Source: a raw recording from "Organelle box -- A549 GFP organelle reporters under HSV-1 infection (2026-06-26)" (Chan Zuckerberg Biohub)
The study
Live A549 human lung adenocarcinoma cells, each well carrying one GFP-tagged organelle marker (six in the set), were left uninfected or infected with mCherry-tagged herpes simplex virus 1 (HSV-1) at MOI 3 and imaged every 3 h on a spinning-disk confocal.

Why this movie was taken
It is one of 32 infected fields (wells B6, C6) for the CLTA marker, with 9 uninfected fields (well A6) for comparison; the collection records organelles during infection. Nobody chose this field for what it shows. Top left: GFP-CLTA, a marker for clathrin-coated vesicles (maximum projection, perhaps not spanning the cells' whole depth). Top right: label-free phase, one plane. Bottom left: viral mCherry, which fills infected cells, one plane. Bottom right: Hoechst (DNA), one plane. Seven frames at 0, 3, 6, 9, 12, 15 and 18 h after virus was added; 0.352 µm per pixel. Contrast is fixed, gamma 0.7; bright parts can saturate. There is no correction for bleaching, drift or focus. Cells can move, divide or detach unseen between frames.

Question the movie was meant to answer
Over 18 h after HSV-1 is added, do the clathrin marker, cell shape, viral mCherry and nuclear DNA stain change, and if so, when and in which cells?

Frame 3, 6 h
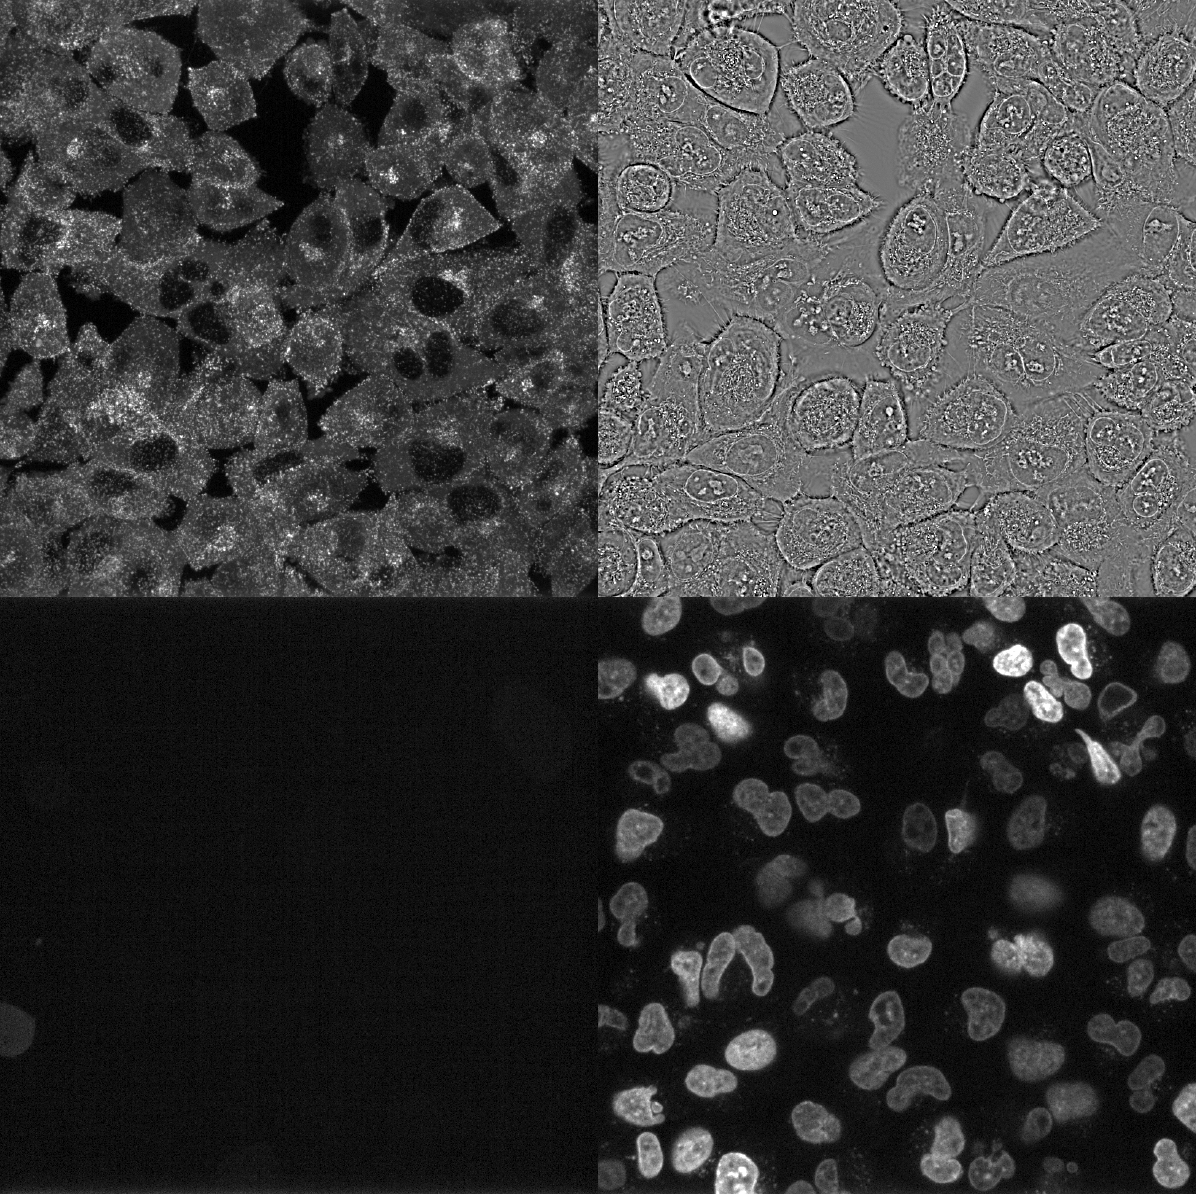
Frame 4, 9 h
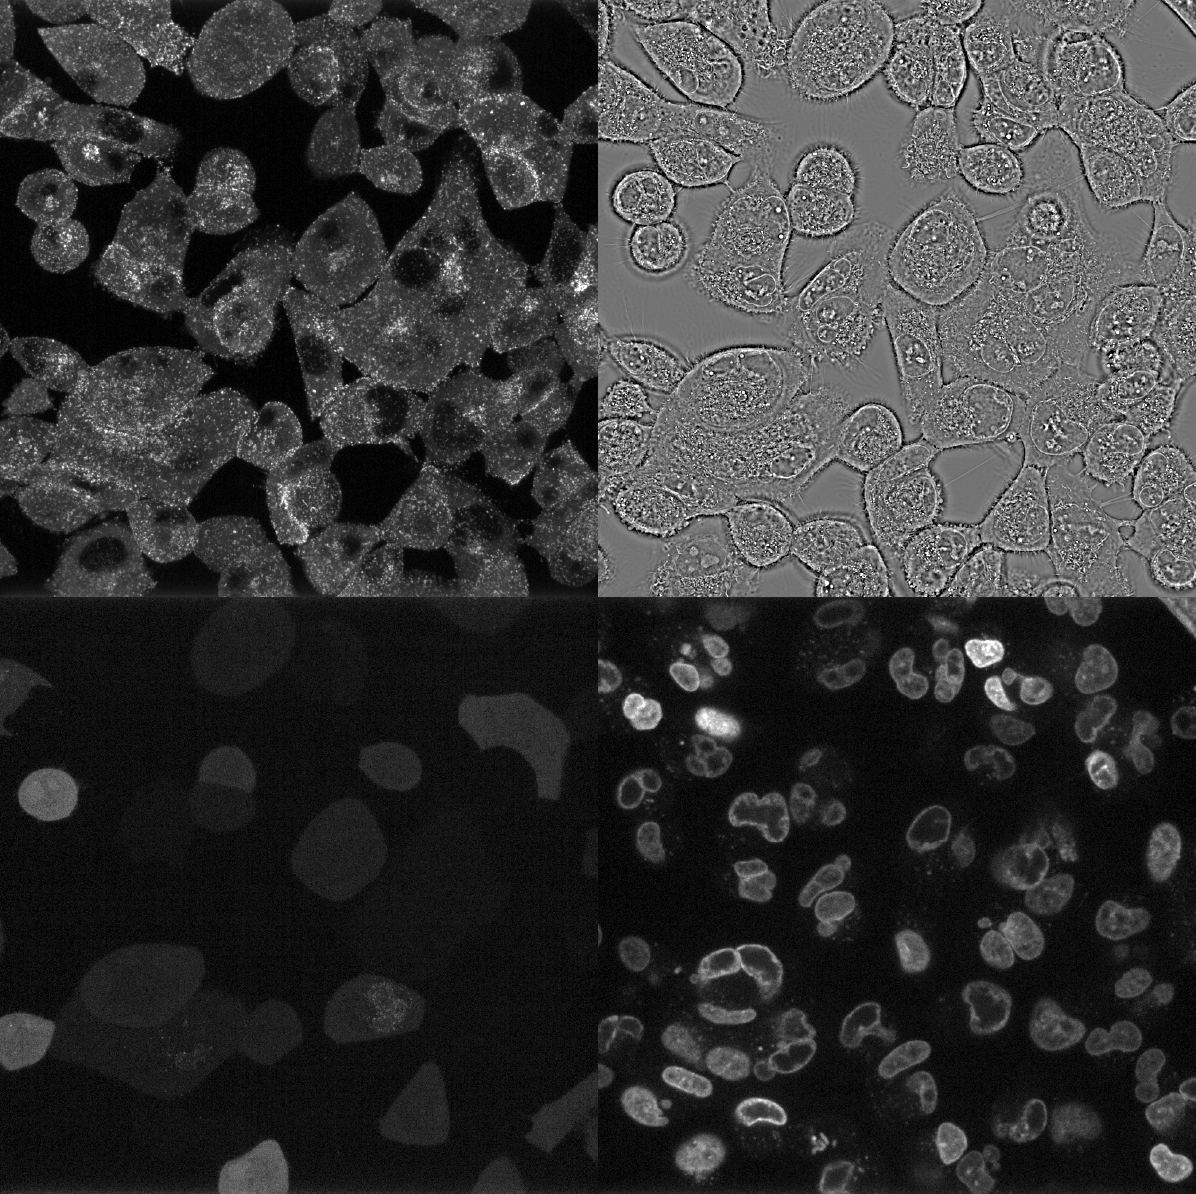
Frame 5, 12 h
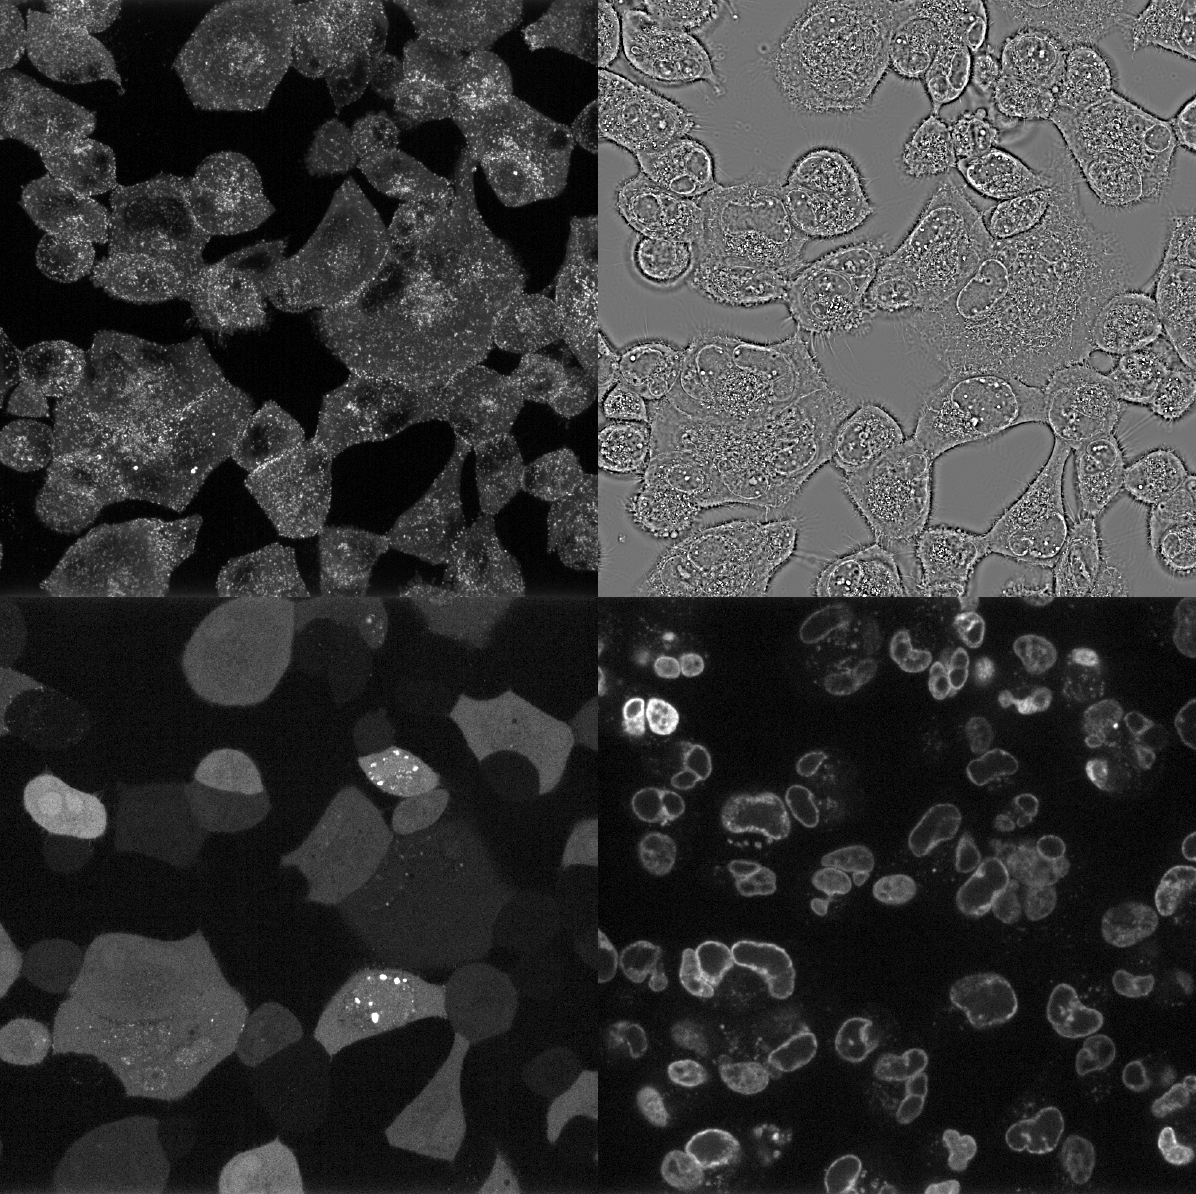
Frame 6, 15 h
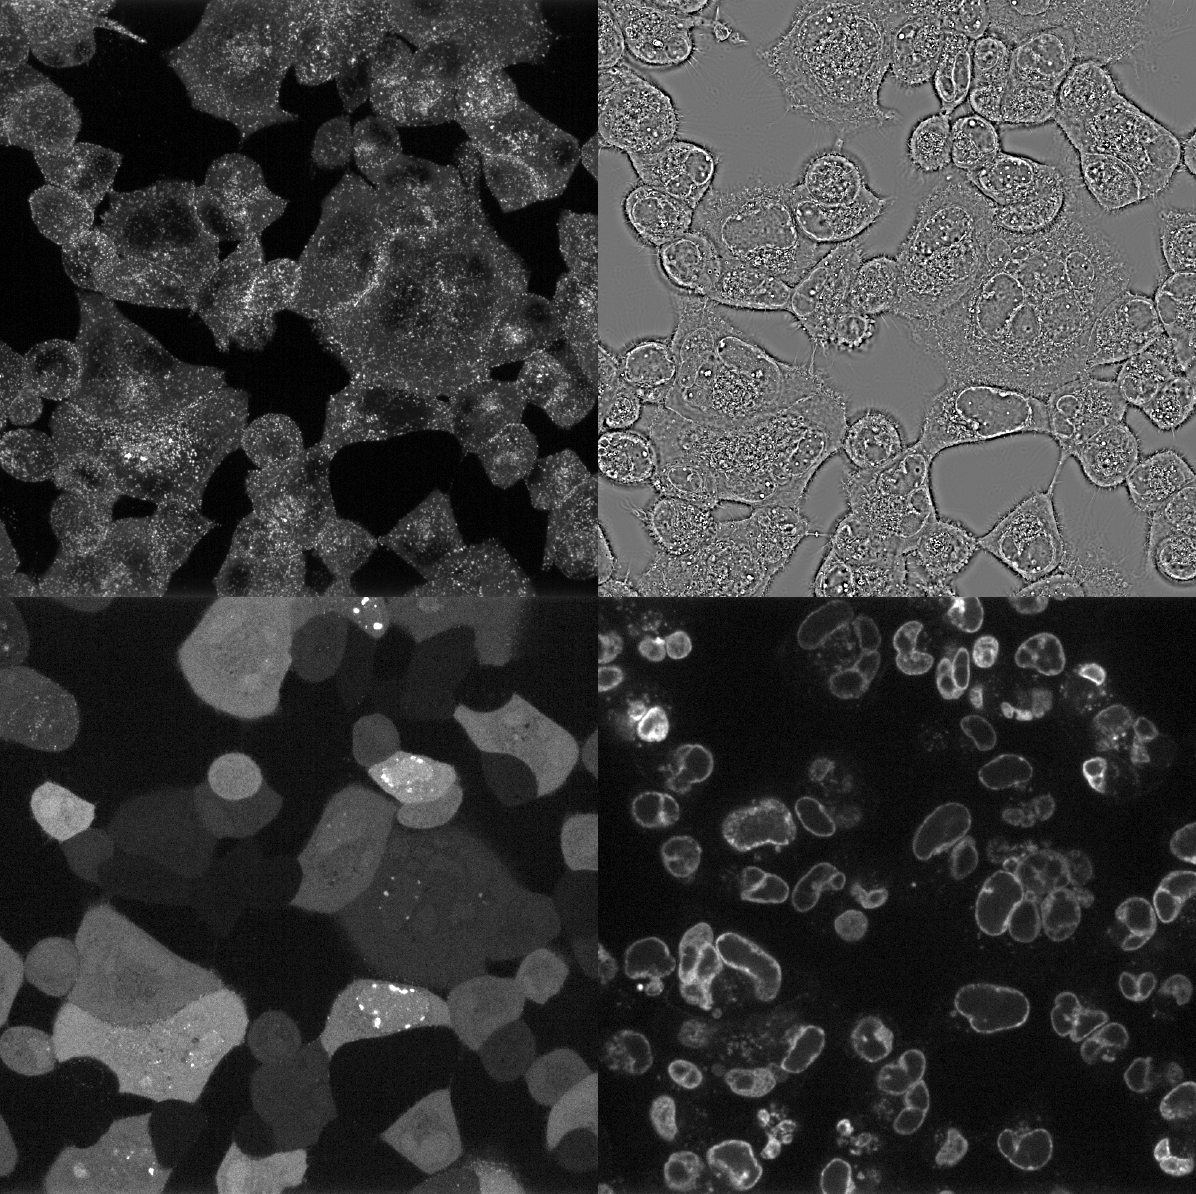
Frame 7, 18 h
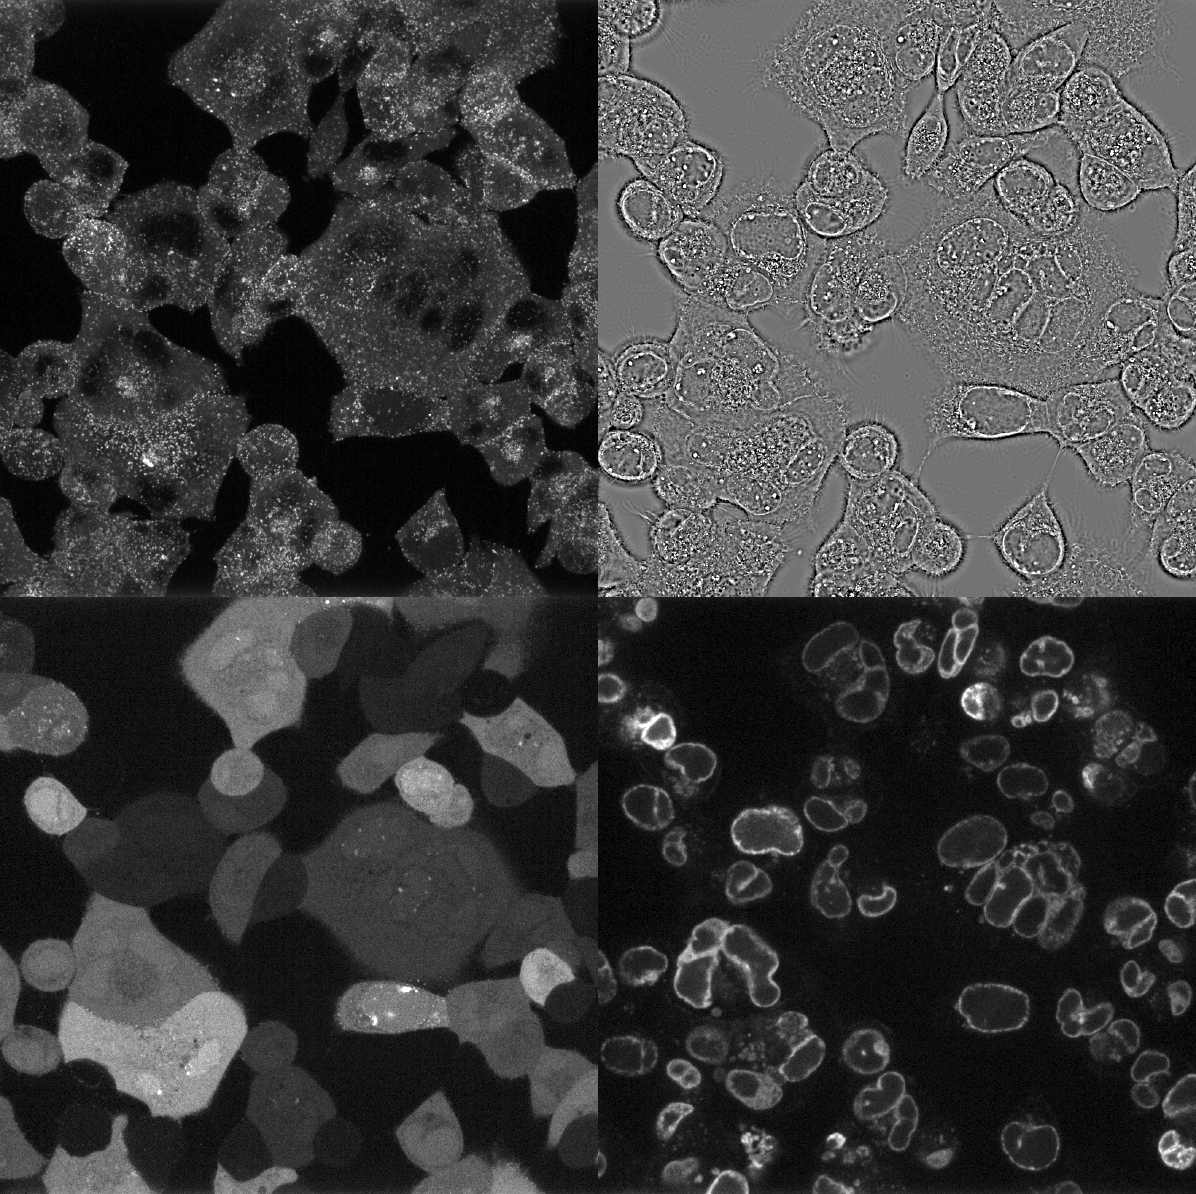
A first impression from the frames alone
Late fusion event that may have left a bright crescent of unfused or pinched-off cytoplasm. Seen: at 15 h a sharp mCherry step separates the brighter neighbour from the multinucleate area. At 18 h the step is gone, the multinucleate area is brighter and uniform, and a large hollow nucleus lies at about the neighbour's former nuclear position, inside that area. This supports fusion. At 18 h there is also a narrow cell of intermediate mCherry, sharply bounded against a dimmer partner, just left of where the neighbour lay. No cell of that brightness was obvious there at 15 h apart from the neighbour itself. The notes do not account for it. Inference: it could be a cytoplasmic remnant excluded from the fusion, a dim cell that brightened and moved in, or the displaced neighbour. The last would undermine the fusion reading. Established: HSV-1 glycoproteins can fuse cells. Fusion so late, joining an already multinucleate cell to one with much higher reporter expression, would be a useful single-cell example.

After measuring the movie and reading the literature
Infected cell merges late into giant cell
In one case, between 15 and 18 hours after herpes virus was added, a bright infected cell appears to have merged its contents and nuclei into a neighbouring many-nucleus cell, while a dim cell nearby, with its own nucleus, separately became bright.

Tests that would settle this cannot be run on these data: there is no minute-scale imaging, no membrane marker, no fusion block, and viral mCherry is one plane. What follows rests on 1 event, not repeated at this late interval in 117 tracked bright nuclei of three other infected fields.

At 15 h the neighbour's cytoplasm was twice as bright in viral mCherry as the multinucleate area (434 against 207), with a sharp step. At 18 h both sides read about 270-290. They moved in opposite directions, which reporter synthesis alone cannot do. Mixing the two pools with no synthesis predicts 268-282; the observed mean is 283-295. Total signal (0.97-1.05) and area (0.96-0.99) are nearly conserved, while the multinucleate area alone gained 1.63-1.83-fold against a median of 1.12-1.16 in tracked cells. The neighbour's large nucleus is followed 12 µm into the joint area and its own mCherry fell from 480 to 336; the smaller one is matched by eye. The clathrin line along the old border weakened, from a peak of 131 to 81, but did not vanish.

Could the imaging make this? The clathrin image is a projection, so it cannot prove a shared membrane. A single mCherry plane could hide an edge if one cell slid over another. Neither would dilute the neighbour's nucleus to the mixed value, and two touching cells at lower left keep their step through 12-18 h. Frame shift is at most 2.5 px.

The crescent is best read as another cell, not leftover cytoplasm. It has its own lobed nucleus, already with DNA at the rim at 15 h; cells are outlined there from 9 h; and a dim cell with its own nucleus lies between it and the merged cell. Its rise (47 to 362) is large. About 8 other cells among 70 dim nuclei rose comparably once mismatches were removed by eye. One nucleus of its group is unaccounted for at 18 h, so transfer or local fusion is not excluded.

Two of three other infected movies show a probable earlier fusion at 9-12 h, with weaker evidence because both sides brightened.

HSV-1 syncytia are long known, and a preference of infected cells to fuse with one another has been suggested from endpoint assays (PMC5962101). The record names no strain, so whether the virus is fusogenic is unknown. What remains is one measured live example in A549 cells. A viral cause is inferred.

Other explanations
1. The neighbour moved left and became the crescent: under 3%. Area 8487 against 4464 px, its nuclei are in the merged cell, and another cell lies between.
2. The crescent is a pinched-off remnant of neighbour cytoplasm: about 4%. It has its own nucleus and lies beyond another cell. Conservation alone does not exclude it, because a modest synthesis rate (about 1.1-1.2-fold) would leave room for a loss similar in size to the crescent's signal.
3. The crescent cell received mCherry from the neighbour, or fused within its own group: about 8%. A bright donor in contact is not seen at 15 h or 18 h.
4. Overlap, focus change or bleaching removed the step: about 3%. mCherry is a single plane, so a cell sliding over another could hide an edge, but neither the nuclear dilution nor the other cells' stable levels fit this. Two touching cells at lower left keep a step throughout: 358/475, 461/971, 513/1208 at 12, 15, 18 h.
5. Synthesis in the multinucleate area without fusion: under 3%. It could raise the core (128, 215, 286) but not lower the neighbour.

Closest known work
Nearest: PMC5962101 (opened, passages read). HSV-1 with salubrinal or syn mutations forms syncytia in Vero cells at 12-24 h; fusion rises with MOI, and the authors suggest infected cells prefer to fuse with other infected cells. Same: late fusion between infected cells. Differs: in the passages read, fixed or flow endpoints, drug or mutants, and no A549 single-cell mixing record. Left as new: one measured live example in A549.
PMC10675736 (opened, passages): HSV-1 strains differ in syncytium formation in Vero cells at 24 h, MOI 0.01, fixed.
PMC9275723 (opened, passages): split-luciferase content mixing by transfected HSV-1 glycoproteins over 8 h; a population assay.
PMC13556964 (opened, passages): review; syncytia reported since 1951, clinical isolates rarely syncytial, syncytial gene mutations.
PMC7948757 (opened, word search only): HSV-1 stage reporter; no fusion passage found.
PMC2453120 (not opened, abstract opening): gB/gK fusogenic oncolytic HSV-1.

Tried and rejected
Missing tests, which cannot be run here: minute-scale imaging, a membrane marker, fusion-blocking antibody, and a full mCherry stack.
Results against the reading: the clathrin border peak only weakens (131 to 81), so my first statement that the line had gone was too strong; the 13 of 70 brightening count shrinks to about 8 after viewing; no late repeat in 117 nuclei.
First nuclear tracking (25 px limit) missed the 33 px move; 42 px recovered it. The limit was relaxed knowing the event, and the looser tracking makes edge mismatches: 2 of the 3 falls in this field at 15-18 h.
First watershed merged cells with background or a bright upper cell; replaced by thresholded regions. The lower-right limit of the multinucleate area is uncertain, so three limits were tried.
Control point 580,240 fell 547 to 336 (0.61); viewed, this is a right-edge area where the cells had changed place and cannot be followed out of the field, so it is unresolved.
Phase registration failed; Hoechst and CLTA were used. A signal deficit equal to the crescent was considered and dropped, as it depends on an assumed synthesis rate.

